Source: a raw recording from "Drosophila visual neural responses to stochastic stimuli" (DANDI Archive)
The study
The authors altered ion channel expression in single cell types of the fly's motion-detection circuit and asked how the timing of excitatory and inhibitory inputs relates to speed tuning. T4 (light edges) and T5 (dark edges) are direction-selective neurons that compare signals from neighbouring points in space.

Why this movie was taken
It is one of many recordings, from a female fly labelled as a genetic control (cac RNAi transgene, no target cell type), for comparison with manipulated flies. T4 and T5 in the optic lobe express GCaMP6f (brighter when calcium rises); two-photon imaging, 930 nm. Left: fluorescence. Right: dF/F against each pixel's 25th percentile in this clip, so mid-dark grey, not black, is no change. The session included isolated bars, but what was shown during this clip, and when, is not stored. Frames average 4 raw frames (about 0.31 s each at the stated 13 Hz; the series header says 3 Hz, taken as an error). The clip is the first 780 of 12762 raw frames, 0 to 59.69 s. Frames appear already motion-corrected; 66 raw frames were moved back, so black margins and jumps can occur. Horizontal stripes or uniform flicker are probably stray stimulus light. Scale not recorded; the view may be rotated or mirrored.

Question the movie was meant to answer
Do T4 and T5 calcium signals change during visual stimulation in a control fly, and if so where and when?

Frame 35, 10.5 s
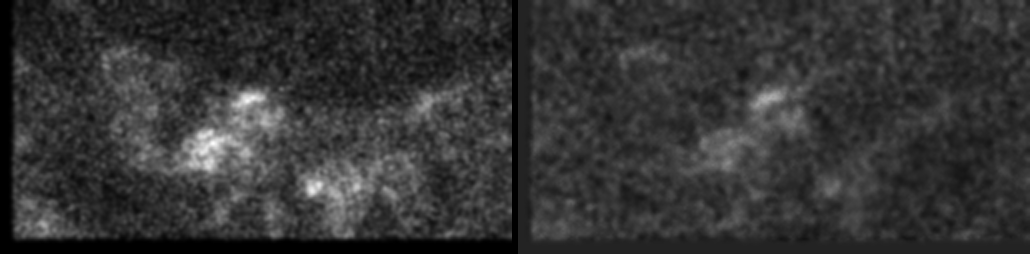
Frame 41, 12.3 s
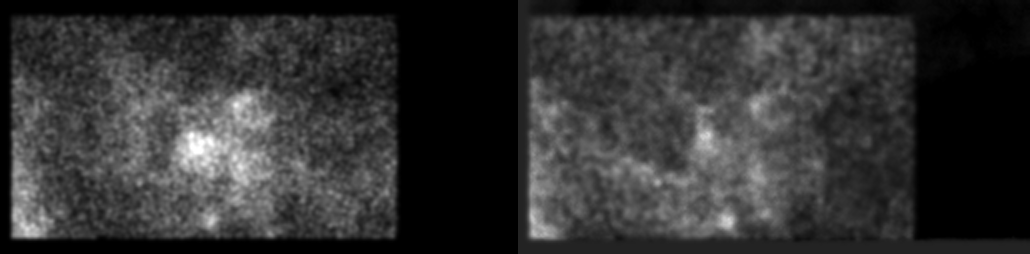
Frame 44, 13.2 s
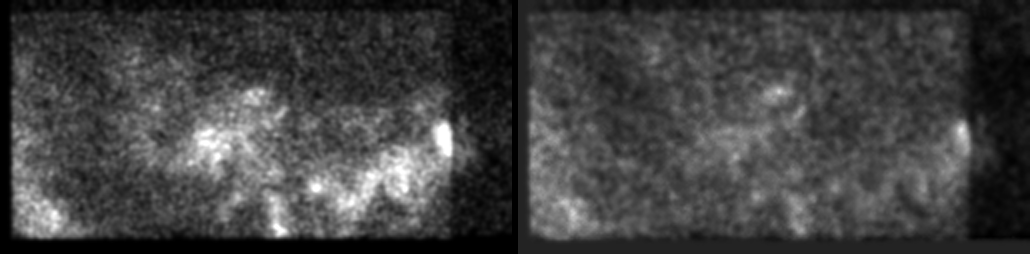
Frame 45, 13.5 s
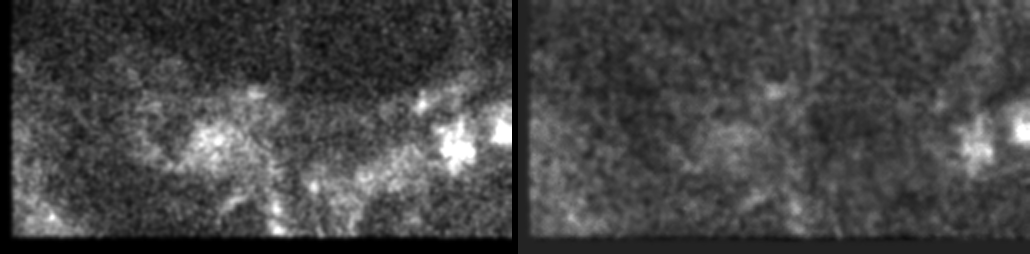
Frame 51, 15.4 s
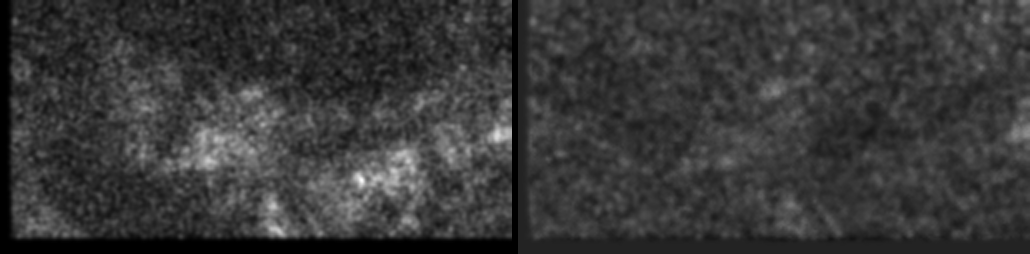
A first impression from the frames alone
Activity onsets fit a hidden cadence of about 12.3 s, which could recover the unstored stimulus timeline. Seen: activity or brightening begins near 8.3-8.6, 33.5, 45.8 and 57.8 s, and the far-arm field-edge group peaks alone at 20.3 s. These times lie close to a 12.3-12.5 s grid. The two near-to-far waves (11.7 and 24.0 s) are also 12.3 s apart. Both lag their grid point by about 3.4 s, whereas the far-to-near waves (33.5 and 45.8 s) start almost on it. Inference: light and dark edges start on a fixed schedule, and the imaged receptive fields lie near the side where far-to-near edges enter. The longer delay is then travel time from the opposite side. The 20.3 s rise, treated in the notes as possibly spontaneous, would coincide with a stimulus start. The grid was chosen after seeing the data and has only five points.

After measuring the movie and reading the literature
Stray light reveals the fly's visual stimulus clock
In six of six fly recordings checked, background light that probably leaks from the visual display rises or falls about every 12 seconds, so an approximate timetable of the unrecorded display can be read back from the first minute of each recording.

What could not be tested comes first. No stimulus log, no stimulus-free movie and no frames after 59.7 s were available, and the source paper could not be opened. The display origin of the cadence is therefore inferred. One direction test also came out against the proposal in its own movie.

T4 and T5 respond to moving light and dark edges, so their activity should follow the display. The reader proposed a cadence of about 12.3 s from five events in one fly. In 6 of 6 movies, three controls and three manipulated, label-poor tissue brightens, holds, darkens, holds and brightens again. With the darkest 4% of pixels and shifted frames removed, traces correlate at 0.925 on average, and half-cycles average 12.19 s from rises and 12.04 s from falls. Individual rise-fall gaps range over 11.3-13.0 s, so 24.2 s for a full cycle is firmer than an even 12 s beat.

Scattered calcium signal is a poor explanation. The plateau persists while neural signal decays and falls before the next neural wave. It adds a mostly similar amount to dim and bright pixels, except where earlier activity was still decaying, notably main's second plateau. Four-frame averaging limits timing to about 0.3 s but cannot create a 24 s cycle shared across flies; nor can moved-back frames, absent by the margin test in four movies. The excerpt limits the claim to about two cycles.

The directional account is only partly supported. Of 24 fly-transitions, 19 run significantly as predicted, 4 are not significant and 1, the main fly's second, runs slightly the wrong way (p = 0.04). Only 2 of 6 flies give all four directions. Lags are longer for both early transitions than both late ones in 5 of 6 flies; other2 is the exception. Windows were set after viewing kymographs, so p values are optimistic. Travel time is inferred, and opposite-lag sums scatter too widely (4.3-10.3 s) to map receptive fields.

The 20.3 s far-arm spot is real but is bright by 20.0 s, before the estimated second start. Other flies show no consistent response then, so its link to the stimulus is not supported. Equal 3.4 s delays and an exact 12.3 s wave gap were not confirmed.

The nearest paper opened, PMC7515906, already describes stimulus light contaminating fly two-photon images. What remains is an approximate timetable for six files: useful bookkeeping, not new biology.

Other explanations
Endogenous rhythm: about 1%. Against: common phase within about 1.5 s in 6 of 6 flies and background that dissociates from neural signal.
Scattered GCaMP or out-of-focus fluorescence making the plateau: below 5%; it probably adds to background overshoots near 12-13 and 35 s. Against: checks.
Motion or moved-back frames: below 3% for the cadence. Against: it survives removal of margin-affected frames (13 main, 15 other3, 0 in four movies). It can distort main transition 2.
Chance: below 1% for the cadence, given 6 of 6.
Lag from subtype or layer latency, not travel: about 30%. For: early synchronous responses near 9-10 s in some flies; only 2 of 6 flies give all four directions. Against: reversed fronts between transitions 1 and 4 in 5 of 6 flies.
Far-arm spot spontaneous or an edge-of-field movement effect: about 80%. For: starts before the estimated start; blocks active near start 2 number 2, 0, 21, 11, 7, 0 in the six flies and exceed all four earlier control times only in other3 (21 against 16) and other5 (7 against 5), while main has 2 against up to 16. Against: start uncertainty is about 0.5 s.

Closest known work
PMC7515906 (passages opened) is nearest: stimulus light in the detection range leaves an artefact in two-photon images of the fly optic lobe. Same: bleed-through of stimulus light. Differs: filtered out, not used as a clock. Left as new: only the approximate timetable for these six files.
PMC5582866 (passages opened): direction-selective T4/T5 responses to ON and OFF edges, by layer. Differs: no recovery of hidden timing.
PMC5047565 (passages opened): topographic T4/T5 terminal responses to gratings. Differs: no fronts or timing.
PMC9474608: not accessible.

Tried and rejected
Ramp fit with bootstrap failed on bounds. Hinges scatter by seconds on falls: per-fly residuals reach 2.4 s. Block rank correlations were inconsistent: 1 v 2 ranged from -0.32 to 0.60 and 1 v 3 from -0.61 to 0.15. Line fits were poor or no better than shuffles for several transitions: main 2, other6 1 and 3, and other2 1. Wave 1-to-2 gaps from those fits are 12.25-15.55 s and 3-to-4 gaps 12.35-14.45 s, so the exact 12.3 s wave gap and equal 3.4 s delays are not confirmed; main gives 15.25 s with the failed fit. Restricted robust slopes replaced these. One literature query on recovering timing from bleed-through is too few to claim priority; searches for the group's other methods papers found none.

